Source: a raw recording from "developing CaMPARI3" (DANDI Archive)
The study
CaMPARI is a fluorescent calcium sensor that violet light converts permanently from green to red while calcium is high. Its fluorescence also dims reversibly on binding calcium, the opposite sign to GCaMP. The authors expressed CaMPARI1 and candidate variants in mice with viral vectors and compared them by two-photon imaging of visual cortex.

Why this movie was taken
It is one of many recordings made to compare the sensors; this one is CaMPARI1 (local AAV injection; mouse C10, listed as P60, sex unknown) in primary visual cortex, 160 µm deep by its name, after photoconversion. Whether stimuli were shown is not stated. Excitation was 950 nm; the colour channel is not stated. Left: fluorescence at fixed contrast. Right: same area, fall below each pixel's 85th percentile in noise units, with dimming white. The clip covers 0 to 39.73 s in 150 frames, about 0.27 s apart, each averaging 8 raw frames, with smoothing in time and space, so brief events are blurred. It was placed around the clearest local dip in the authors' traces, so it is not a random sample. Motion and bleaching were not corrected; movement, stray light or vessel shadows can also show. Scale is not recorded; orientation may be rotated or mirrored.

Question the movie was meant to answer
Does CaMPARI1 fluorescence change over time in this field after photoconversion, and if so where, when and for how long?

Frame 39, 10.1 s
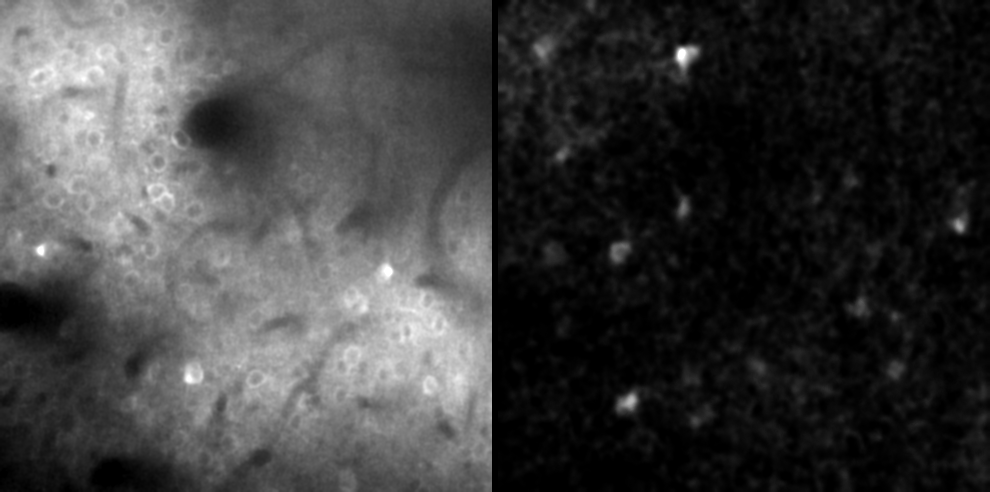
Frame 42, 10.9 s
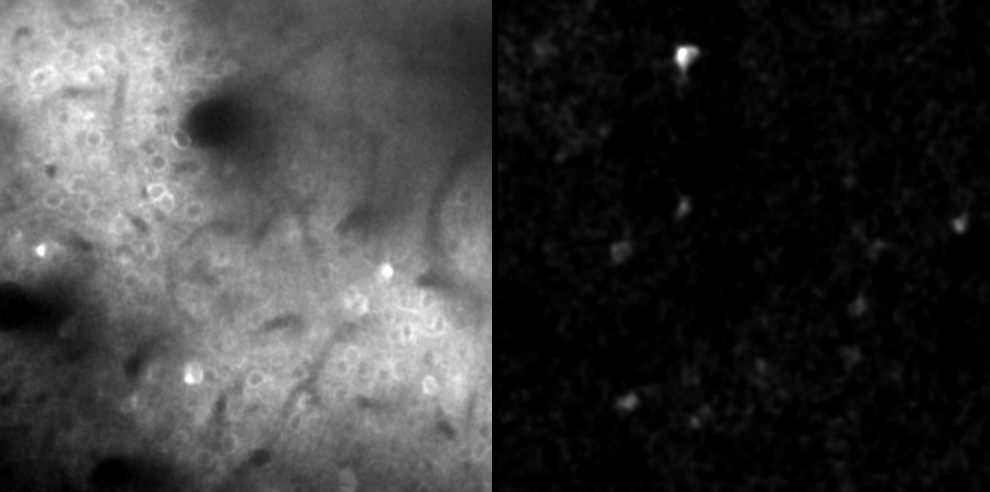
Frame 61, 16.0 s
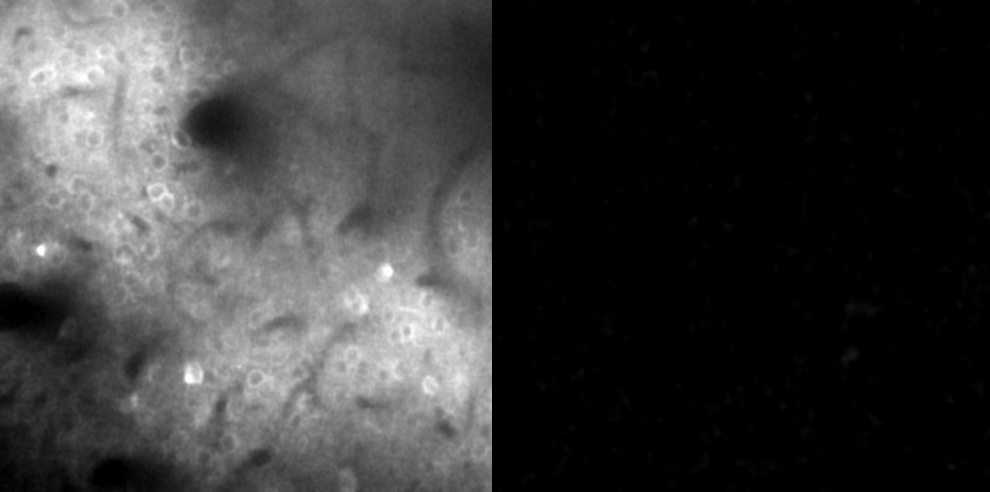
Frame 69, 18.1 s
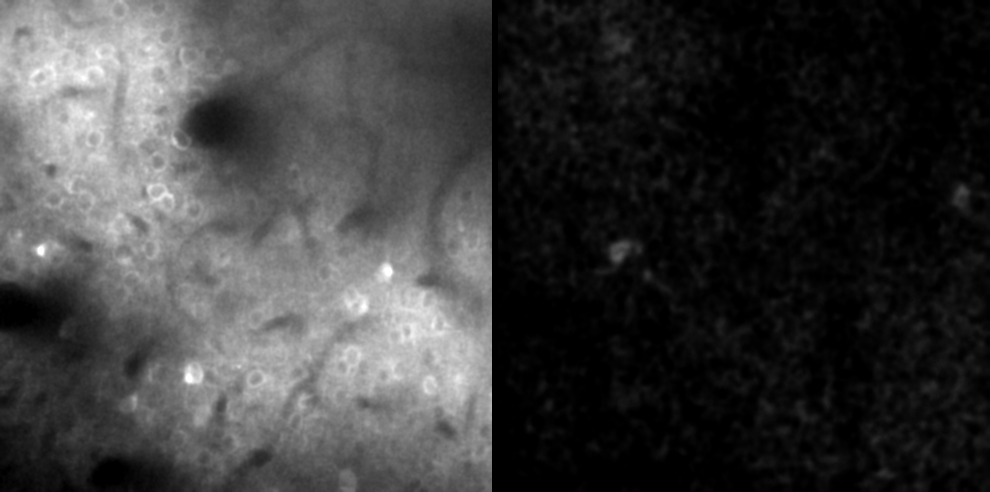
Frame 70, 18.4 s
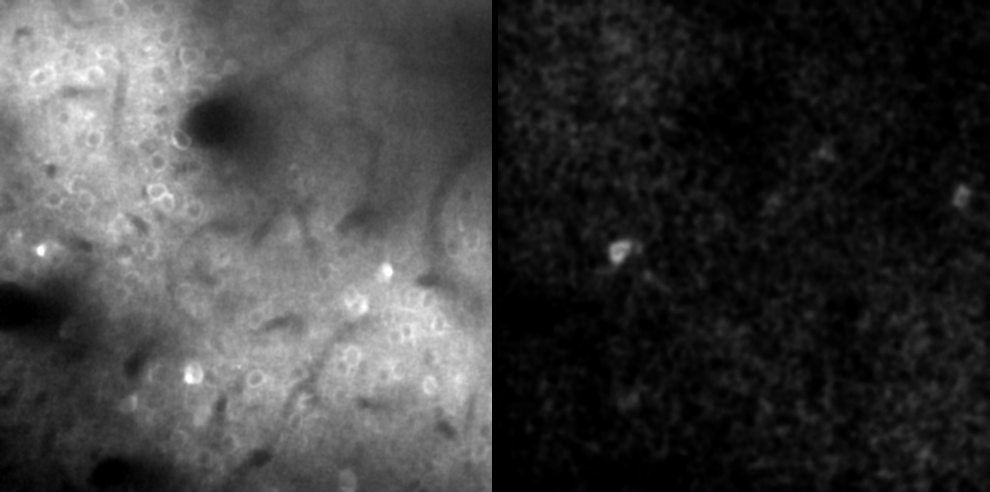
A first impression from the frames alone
Two of the strongest bursts start about 3.5-4 s after the shared rise, while the haze is waning: candidate stimulus-offset neurons. Seen: the upper-edge neuron dims mainly after 9.3 s and is deepest at 10.4 s. The lower-right neuron drops from 34.1 s and is deepest at about 35.5 s. Measured from the episodes' half-rises (about 5.9 and 30.3 s), both begin near 3.4-3.8 s, when most other neurons and the neuropil are plateauing or recovering. Established: some visual cortex neurons respond when a stimulus ends, and published work with this sensor used 4 s gratings. Inference: the matched delay in two distant cells would fit an OFF response or rebound after inhibition. The notes called these only late or fresh bursts. No comparable late joiner was seen in the second episode, so the evidence is two events.

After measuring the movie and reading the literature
Late-firing visual neurons, cause not settled
In a mouse visual-cortex movie that repeats a 12-second rhythm, two neurons show strong calcium bursts about 3.8 and 4.5 seconds after the shared response began, close to when a 4-second picture may have ended, but no picture times were saved, each strong burst was seen once, and the timing is not beyond chance, so we cannot say these cells respond to a picture disappearing.

What could not be tested comes first. The file stores no stimulus times, the full recording was unavailable, and grating duration cannot be varied, so an OFF response cannot be proved here. The one test that could be run, asking whether late bursts cluster more than chance when the window is not chosen in advance, was negative (P = 0.27).

What is seen: CaMPARI dims when calcium rises. Most responding cells dim with the neuropil at about 6, 18 and 30 s. Two named cells, two of two, burst late: the upper-edge cell loses 20% with half-rise at 9.81 s and the lower-right cell 18% at 34.82 s, that is 3.83 and 4.52 s after the field. The field does not move, whole somata dim, and rises are as quick as those of prompt cells. Two further cells join the lower-right cell at 34.8 s. So 4 of 15 strong onsets are late, but as three are simultaneous they amount to two events.

What favours an OFF reading: a 12 s rhythm tied to recording start in several movies, including one labelled as stimulated; a related study using 4 s gratings and 8 s blanks at the same wavelength and rate; and prompt cells that recover from about 4 s on. A 4 s grating is a fair inference, and the lower-right cell then fits its end.

What counts against it: the scan test; the two delays differ by 0.7-1.1 s depending on reference, so the 'matched delay' is loose; the upper-edge cell starts at 9.14 s, no later than the inferred grating end at 9.17 s and before prompt cells recover; the lower-right cell also dims weakly early in its episode; neither is strong in more than one of three episodes; other bursts occur off phase. No late joiner appeared in five other movies, and in the two tested the detector recovers 70 of 72 injected 10-20% bursts, though these movies hold almost no strong prompt cells either.

Averaging and smoothing blur starts by up to half a second, and the clip was chosen for a clear dip, so frequency cannot be inferred.

The nearest opened papers are PMC6202339 by assay and PMC8655498 by biology, where V1 units respond when a grating stops. OFF responses are established. I hold an offset link and spontaneous bursts equally likely, about 40% each, and a late within-grating response at 15%. The decisive step is to fold the full recording by stimulus and direction.

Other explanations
(a) Spontaneous or network bursts at that time, about 40%. For: scan-corrected P = 0.27; B, P and Q are one simultaneous event, so there are only two independent late events (uncorrected P 0.14); other off-phase bursts occur (C at 13.6 s, P at 12.8 s). Against: weak same-phase dips of A and B in one other episode each, found after the fact; no whole-field neuropil event at 35 s.
(b) Late response within the grating (slow build-up or a late phase of the drift), about 15%. For: A's foot (9.14 s) coincides with or precedes the end predicted by an 8 s blank first schedule (9.17 s), leaving no latency for an OFF response, and precedes the prompt cells' recovery (9.9-10.4 s). Against: does not fit B and P; the predicted end is itself inferred, and smoothing can pull feet early.
(c) Artefact (motion, bleaching, subtraction, display), under 5%: whole-soma loss, no drift, same timing unsubtracted.
(d) Slow sensor kinetics alone, under 5%: 20-80% rises of A and B (0.6-0.7 s) are no slower than prompt cells D1 and E3 (0.8 s).

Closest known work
Nearest by assay: PMC6202339 (opened), CaMPARI2 in mouse V1, 950 nm, 30 Hz, 4 s grating then 8 s blank. Same assay and matching cycle; passages read report direction responses, not offset responses; different sensor version.
PMC9871923 (opened): CaMPARI1 in mouse V1, 4 s gratings, 4 or 8 s gray; responses measured during gratings only.
Nearest by biology: PMC8655498 (opened), mouse V1 units respond when a drifting grating suddenly stops; 60% reliably, of either sign. Similar in marking the end of motion; differs in that the grating stays visible, mice are awake, electrodes.
PMC4537103 (opened): delayed V1 reactivation after a brief grating flash, also by calcium imaging; not stimulus end after 4 s.
PMC11015011 (opened for offset terms, no match). PMC8057817 and PMC9525174 (search listing only): auditory cortex OFF responses.
Left as new: at most that a dimming CaMPARI1 recording shows late single-cell bursts; OFF responses in visual cortex are established knowledge.

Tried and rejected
Withdrawn from my first version: (1) that the other movies had almost no power: injection shows otherwise in two; (2) that A's delay is identical in two episodes and B's class distinct: against the field A lags 3.83 and 3.45 s, so the agreement depended on the reference cell; (3) the uncorrected P of 0.01 and the P of 0.03 for P and Q: superseded by the scan test.
Rejected: motion and splicing, slow kinetics. The weak-event histogram was near noise.
Could averaging, smoothing, projection or excerpting have produced it? There is no projection. Averaging 8 raw frames and 0.4 s smoothing cannot create an isolated burst, but blur feet by up to about 0.5 s, as large as the A-to-end mismatch; half-rises are less affected. The excerpt was placed around the clearest local dip, which favours clips with strong single-cell bursts, so their frequency here is not representative. The right panel's scaling was not used for measurement.
Unexplained: 9640 frames hold 26.8 cycles of 12 s, but exactly about 40 of 8 s. An 8 s cycle does not fit the field rhythm. Two movies (other2, other6) are irregular.
First script failed on an import.

